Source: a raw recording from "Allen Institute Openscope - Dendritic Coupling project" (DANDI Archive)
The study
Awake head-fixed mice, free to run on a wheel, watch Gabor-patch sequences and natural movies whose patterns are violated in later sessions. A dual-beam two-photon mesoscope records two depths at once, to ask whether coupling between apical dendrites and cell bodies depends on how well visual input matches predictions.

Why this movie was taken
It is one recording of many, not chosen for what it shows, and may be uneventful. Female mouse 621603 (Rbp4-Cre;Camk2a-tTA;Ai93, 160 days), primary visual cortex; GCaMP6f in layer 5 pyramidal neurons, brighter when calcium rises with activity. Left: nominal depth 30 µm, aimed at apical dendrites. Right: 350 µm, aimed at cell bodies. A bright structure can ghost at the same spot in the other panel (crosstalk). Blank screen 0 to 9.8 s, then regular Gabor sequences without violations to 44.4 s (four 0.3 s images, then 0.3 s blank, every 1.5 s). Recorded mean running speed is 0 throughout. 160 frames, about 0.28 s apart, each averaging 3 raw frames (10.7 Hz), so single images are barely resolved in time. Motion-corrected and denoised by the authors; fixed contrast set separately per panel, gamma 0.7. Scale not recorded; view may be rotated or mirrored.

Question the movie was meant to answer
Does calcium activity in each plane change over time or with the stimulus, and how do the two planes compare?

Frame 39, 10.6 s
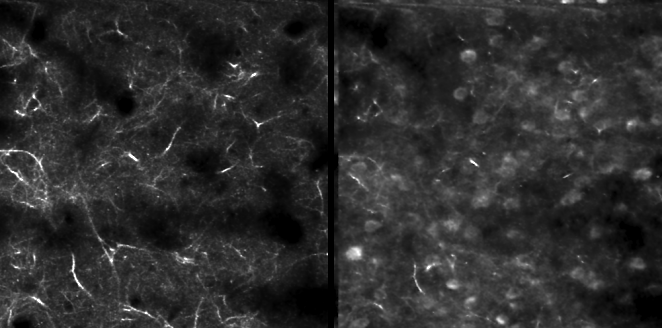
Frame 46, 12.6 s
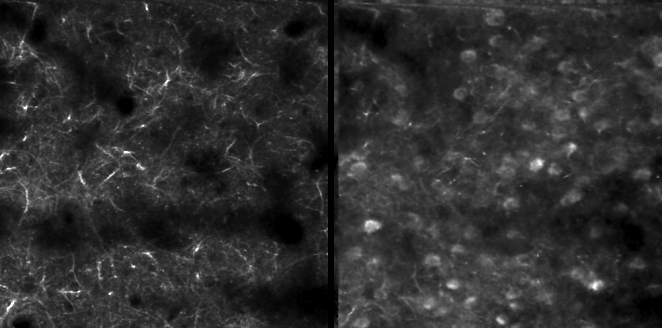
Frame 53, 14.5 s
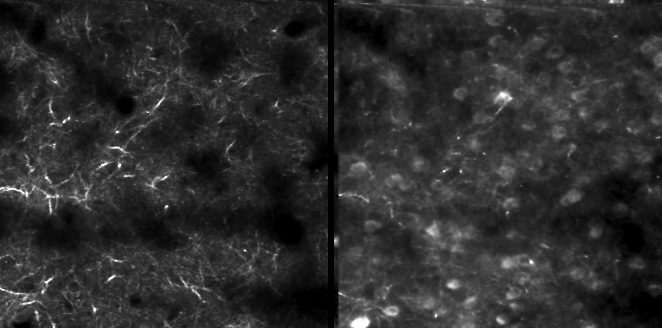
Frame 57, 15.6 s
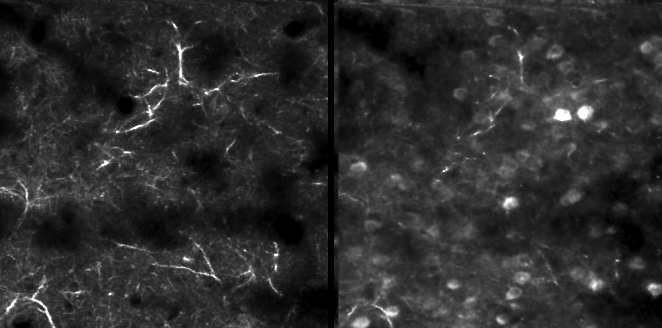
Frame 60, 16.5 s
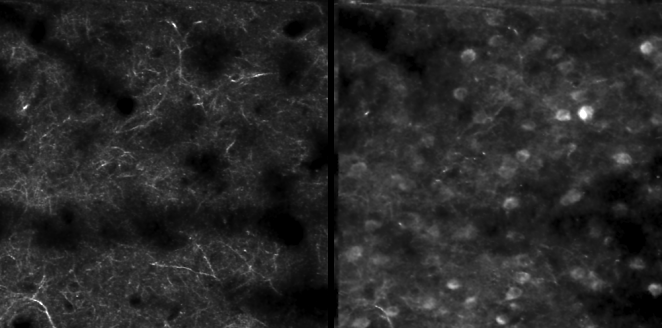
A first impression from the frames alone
A marginal soma fires in both strong events of the recurring tuft ensemble: a candidate soma-tuft match. Seen: the short thick dendrite, its long thin neighbour and a horizontal branch light together at 0.0, about 10.1-11.2 and 23.7-24.3 s. One marginal soma, at the same position each time, is very bright at 10.1-10.6 s and clearly raised at 23.7-24.3 s, and is otherwise mostly dim. At 10 s it starts before the branches peak and fades while they persist. Inference: this could be one neuron whose spikes precede tuft calcium, the match the notes lacked. Against it: the soma is not bright at 0.0 s, when the branches are, and shared drive could pair two cells. If it is one cell, the 0.0 s event would be a tuft event with little somatic signal.

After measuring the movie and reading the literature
Cell body paired with dendrites is probably coincidence
A deep cell body lit up in two of five bursts of a group of surface branches, but it also lit up once without them and did not follow the same branches six days later, so the two are probably not one neuron, though this is not proven.

The question is whether a deep cell body and a set of surface branches are one layer 5 neuron. What cannot be done here comes first: no trunk can be traced between planes, and only 44 s of each session is available. What follows is about one soma and one set of branches.

The sighting is real. A soma-shaped object in a fixed place brightens in frames 36-41 and 85-87, about a frame ahead of the thick dendrite. It is not drift or a ghost of the dendrite. At 0.0 s it is at baseline, as the reader said.

The reader missed three events. At frame 61 the soma fires, more strongly than at 24 s, and the branches stay flat. At 5.9 and 7.0 s the thick branch fires and the soma stays flat. So two of three soma events and two of five branch events are shared. A strongly coupled layer 5 cell should rarely show tuft events without a somatic one (PMC6974354).

Chance pairs are easy to find. In wide windows 17 and 16 of 103 ROIs peak; 2.6 doubles are expected and four seen, and shifted data give at least one double in 92% of runs. But this evidence is not one-sided. Among the 65 brighter ROIs this soma ranks first by correlation, no shift of the trace equalled it when tested alone, and tight windows give three doubles against 1.1 expected. Allowing for the choice of cell, some ROI does as well in 18-24% of shifts. The statistics alone are therefore inconclusive; the unmatched events and the second session carry the argument.

In the next session of the same mouse both planes register (local correlation 0.88 and 0.68). The thick and thin branches again fire together, at frames 42, 93 and 104 (r 0.89), a positive control which suggests they share a dendrite system. The soma site peaks at frame 38, 1.1 s before the first, with small rises near 86 and 147-148, and is flat at the other two branch events at five ROI positions. It is dimmer there, in a nominally 5 µm deeper plane, so weak events could be missed.

Most likely these are two neurons (about 80%). The link, perhaps shared drive at Gabor onset, is inferred and untested. Averaging blurs the lead, saturation clips the soma peak, and the short excerpt limits the counts, but none of these creates the unmatched events. No paper for this dandiset was found. The result is an unsupported candidate match.

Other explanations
1. One neuron with asymmetric coupling (about 12%). The 16.8 s soma-only event is allowed: PMC6974354 reports about 39% of somatic events undetected in the tuft. Against: three of five branch events here have a silent soma, whereas that paper finds almost all tuft events in the soma; the next session adds two fully silent ones and one that follows a soma peak by 1.1 s.
2. One neuron with tuft and soma decoupled in both directions (about 6%). Fits the counts, but needs an unusual cell; cannot be told from two cells without a traced trunk.
3. Crosstalk, drift or repeated frames creating the soma signal (about 2%). The thick dendrite ghosts into the deep panel about 9 px right and 5 px down, away from the soma; the soma is soma-shaped; drift is at most 0.3 px and no frames are duplicated; the shallow site under it does not follow frames 60-62.
4. Denoising and 3-frame averaging (0.28 s) cannot produce separate events 1-7 s apart, but they blur the claimed lead to about one frame, and saturation clips the soma peak. The 44 s excerpt is why only five branch events can be counted.

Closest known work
PMC6974354 (opened at matched passages) is nearest: soma, trunk and tuft of layer 5 neurons imaged near-simultaneously in awake V1. Same: tuft branches fire together; some somatic events do not reach the tuft. Different: there the compartments are assigned to one cell and almost every tuft event has a somatic one; here three of five branch events do not. Nothing is left as new, because the pairing itself is unproven.
PMC10860604 (opened at matched passages): same programme, Gabor sequences; dendrites and somata not from the same neurons.
PMC10192216 (opened at matched passages): data descriptor, tracks segments and somata over days; no soma-tuft pairing in the passages read.
PMC6639136 (Beaulieu-Laroche 2019): could not be opened, known only through citation.

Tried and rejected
- Single-cell shift tests (p 0.007; 0 of 59 and 0 of 88): favour the pair, but ignore that the soma was chosen from about 100; the max-over-ROIs version gives 18-24%.
- Window choice: wide windows (36-41, 83-88) give 4 seen against 2.6 expected, tight ones 3 against 1.1; restricted to 65 bright ROIs, 2 against 1.9 and 1 against 0.9. So the excess depends on dim ROIs and windows.
- Event matching on frames 22, 26, 40, 87: six ROIs match 2 of 4, none more.
- Soma (232, 11), bright in frame 1 (0.56), as owner of the 0.0 s event: later events only at frames 121-157, with no branches.
- Soma (261, 40), bright beside the branch at frame 22: events at 12, 22 and 30 only.
- ROI (200, 147), top by correlation: dim patch, peak 0.13, not a convincing soma.
- Any ROI tracking the branch on both days: best has r 0.39 and 0.46 (54, 134), none convincing. The true soma may be outside the plane or field.
- rec_15983798: field shifted about (-32, +57) px and 5 µm deeper by nominal depth, no clear thick-branch event.

